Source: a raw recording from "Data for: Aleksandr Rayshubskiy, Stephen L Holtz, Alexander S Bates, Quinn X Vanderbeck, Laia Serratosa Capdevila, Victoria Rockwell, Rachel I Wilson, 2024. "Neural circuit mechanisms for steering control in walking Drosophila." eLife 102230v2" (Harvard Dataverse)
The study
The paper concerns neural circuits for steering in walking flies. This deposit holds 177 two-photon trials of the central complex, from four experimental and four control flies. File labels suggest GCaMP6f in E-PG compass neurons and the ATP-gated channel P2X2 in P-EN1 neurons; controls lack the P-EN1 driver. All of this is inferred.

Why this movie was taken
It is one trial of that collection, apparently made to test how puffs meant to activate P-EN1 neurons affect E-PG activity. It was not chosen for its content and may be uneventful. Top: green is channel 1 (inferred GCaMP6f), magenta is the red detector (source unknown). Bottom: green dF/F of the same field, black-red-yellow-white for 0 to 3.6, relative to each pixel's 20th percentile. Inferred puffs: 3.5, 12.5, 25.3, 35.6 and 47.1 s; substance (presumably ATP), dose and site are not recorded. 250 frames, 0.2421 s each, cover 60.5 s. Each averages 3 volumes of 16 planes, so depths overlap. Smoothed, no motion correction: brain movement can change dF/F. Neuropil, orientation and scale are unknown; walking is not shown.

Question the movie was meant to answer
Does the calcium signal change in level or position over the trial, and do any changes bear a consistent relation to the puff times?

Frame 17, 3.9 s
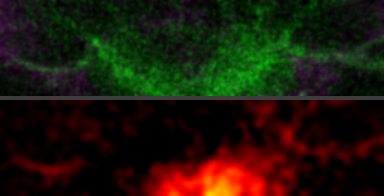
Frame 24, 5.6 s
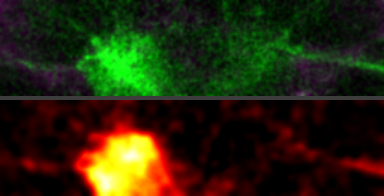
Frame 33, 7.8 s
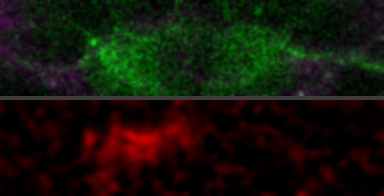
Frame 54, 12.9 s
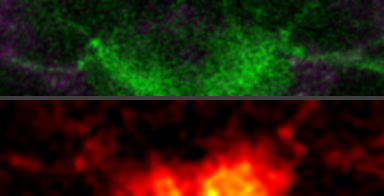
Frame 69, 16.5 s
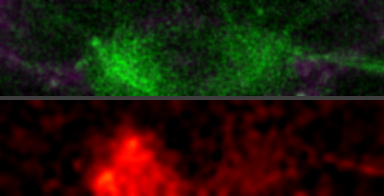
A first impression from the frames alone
Five inferred puffs bring the compass bump to the same wedges from different starting positions. Seen: after each inferred puff (3.5, 12.5, 25.3, 35.6, 47.1 s) the lower wedges rise steeply within about 0.4 s and peak after roughly 0.7-1.3 s. The activity beforehand differed: a weak bump drifting to the lower midline (1), a strong bump in the other half (2), a weak bump higher in the same half (3), faint activity opposite with target wedges at baseline (4), and a split focus on the arc and upper side (5). The notes report that these wedges stay below 0.7 dF/F on average outside the three seconds after puffs. Known: P-EN1 cells excite E-PG cells about one wedge away from their matching E-PG partners. Inference: this looks like place-specific drive that resets the bump, not a fixed rotation from wherever it was. A sensory or turning response is less likely to land at one site, but walking is not shown.

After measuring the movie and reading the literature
Puffs pull the compass bump to one place
In this recording all five brief puffs, very probably ATP exciting turn-signalling cells, moved the fly's compass activity for about two seconds to the same part of the ring from different starting places, something the authors already describe in their Methods.

A fly's compass is a ring of E-PG neurons in which one patch of activity, the bump, marks heading; P-EN1 neurons move it when the fly turns. Three tests the claim needs could not be run: moving the pipette, aligning to walking, and controls with the target wedges in view.

In this movie 5 of 5 puffs brought the bump to one place. In the lower image-right wedges dF/F rose from 0.1-0.5 to 2.9-3.5, peaking 0.8-1.1 s after each puff, and reached only 0.68 outside the three seconds after puffs. Bump angle was scattered before (R 0.30; two starts weak) and 134-151 deg after (R 0.99), with displacements from -107 to +65 deg. The result does not depend on the chosen ring centre, and no shifted set of puff times matches it. The previous bump vanished meanwhile, so this is replacement. In-plane movement and saturation are too small to explain it. Averaging over depth and a truncated lower ring may tighten the angles but could not swap sides at each puff; depth motion is untested.

Repetition is less uniform. In fly 19, trial 13 repeats it (5 of 5, 131-171 deg). Trials 17 (2 of 3) and 29 (3 of 4 separable puffs) are partial, not above chance taken alone, and their starts were too alike to separate a reset from a fixed shift. Over all four movies 15 of 17 puffs landed at 121-171 deg; the others at 200 and 261. Neither of two control flies shows a puff-locked place, but the target is out of field in both and one is dim.

The best reading, for the two flies counted, is place-specific drive: a fixed pipette excites P-EN1 cells of a few bridge glomeruli, these excite particular E-PG wedges, and ring competition silences the old bump. The movie shows the landing and the replacement; the cause and mechanism come from the paper or are inferred. A startle turn fits worse, since direction depends on the start and landing does not.

The nearest known result that I opened is the source itself. Its Methods place the ATP pipette near glomerulus 4 and state that 'the bump tended to jump to the same location in every trial'; puffs were hand-timed to obtain large jumps, so starts were not random. By captions, Figure 4B compares jump rates with controls and 4C1 shows position change. The earlier Green papers were not readable here. Only this trial's numbers are new.

After all five jumps activity next gathered on the opposite side, but 0 of 3 fly 19 movies show this. The finding is real, well read, and already explained by the authors.

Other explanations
1) Fixed angular shift (P-EN1 as pure velocity input). Against: displacement -107 to +65 deg in the main movie, -132 to +127 deg in trial 13; pooled 17 puffs, landing R 0.87, displacement R 0.51, start R 0.59. For: trial 17 alone fits a shift slightly better (displacement R 0.90, landing R 0.87), trial 29 does not decide, and in trial 13 four of five displacements are similar (-88 to -132 deg), so rejection there rests on one puff from the top of the ring. About 4%.
2) Sensory or startle turn. For: walking not shown; the target is out of view in controls. Against: direction depends on start while landing does not, and the paper reports turns following later and DNa02 not depolarised in the first 0.5 s. About 3%.
3) Movement, focus, or projection artefact. 16 planes and 3 volumes are averaged and the lower ring is truncated; this could blur position or tighten angles but could not light one side while extinguishing the other at five puffs and at no other time. In-plane shifts are small in the main movie; fly 19 moves up to 6 px. Depth motion untested. About 2%.
4) Experimenter timing: puffs were triggered by hand to maximise jumps, so starts are not random. This limits a slope test but does not create one landing place.

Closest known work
Nearest, opened: PMC12279373 (passages): same dataset, states the same observation in words. Left as new: only the per-puff numbers for this trial.
Green et al. 2019: cited by the source as the PEN1 stimulation procedure and earlier bump jumps; guessed id not in the open collection, not read.
Green et al. 2017: from memory, local P-EN stimulation repositioning the bump; a lead only, guessed id not available.
PMC5440168 (opened, passages): optogenetic P-EN activation excites E-PG in dissected brains; no local stimulation with bump tracking in the passages read.
PMC10881397 (opened, passages): P2X2/ATP in the bridge, but PFL2 cells and turning.
PMC10881393 (opened, passages): nothing comparable found.

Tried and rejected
In-plane movement and saturation: too small in the main movie. Choice of ring centre and aspect: does not change the result. Fixed-shift model: rejected in the main movie, less firmly in trial 13, not separable in trials 17 and 29. Image correlation between puffs without any ring model: supports main (0.97 after, 0.33 before) and trial 13 (0.88, 0.56), but goes against trials 17 (0.24, 0.69) and 29 (0.42, 0.68), partly because of the exceptions and of clustered starts. Second fixed destination: not in fly 19. Controls at the same wedges: out of field. Five-movie allowance spent, so no-puff trials unexamined. Other searches gave no closer paper than the source.

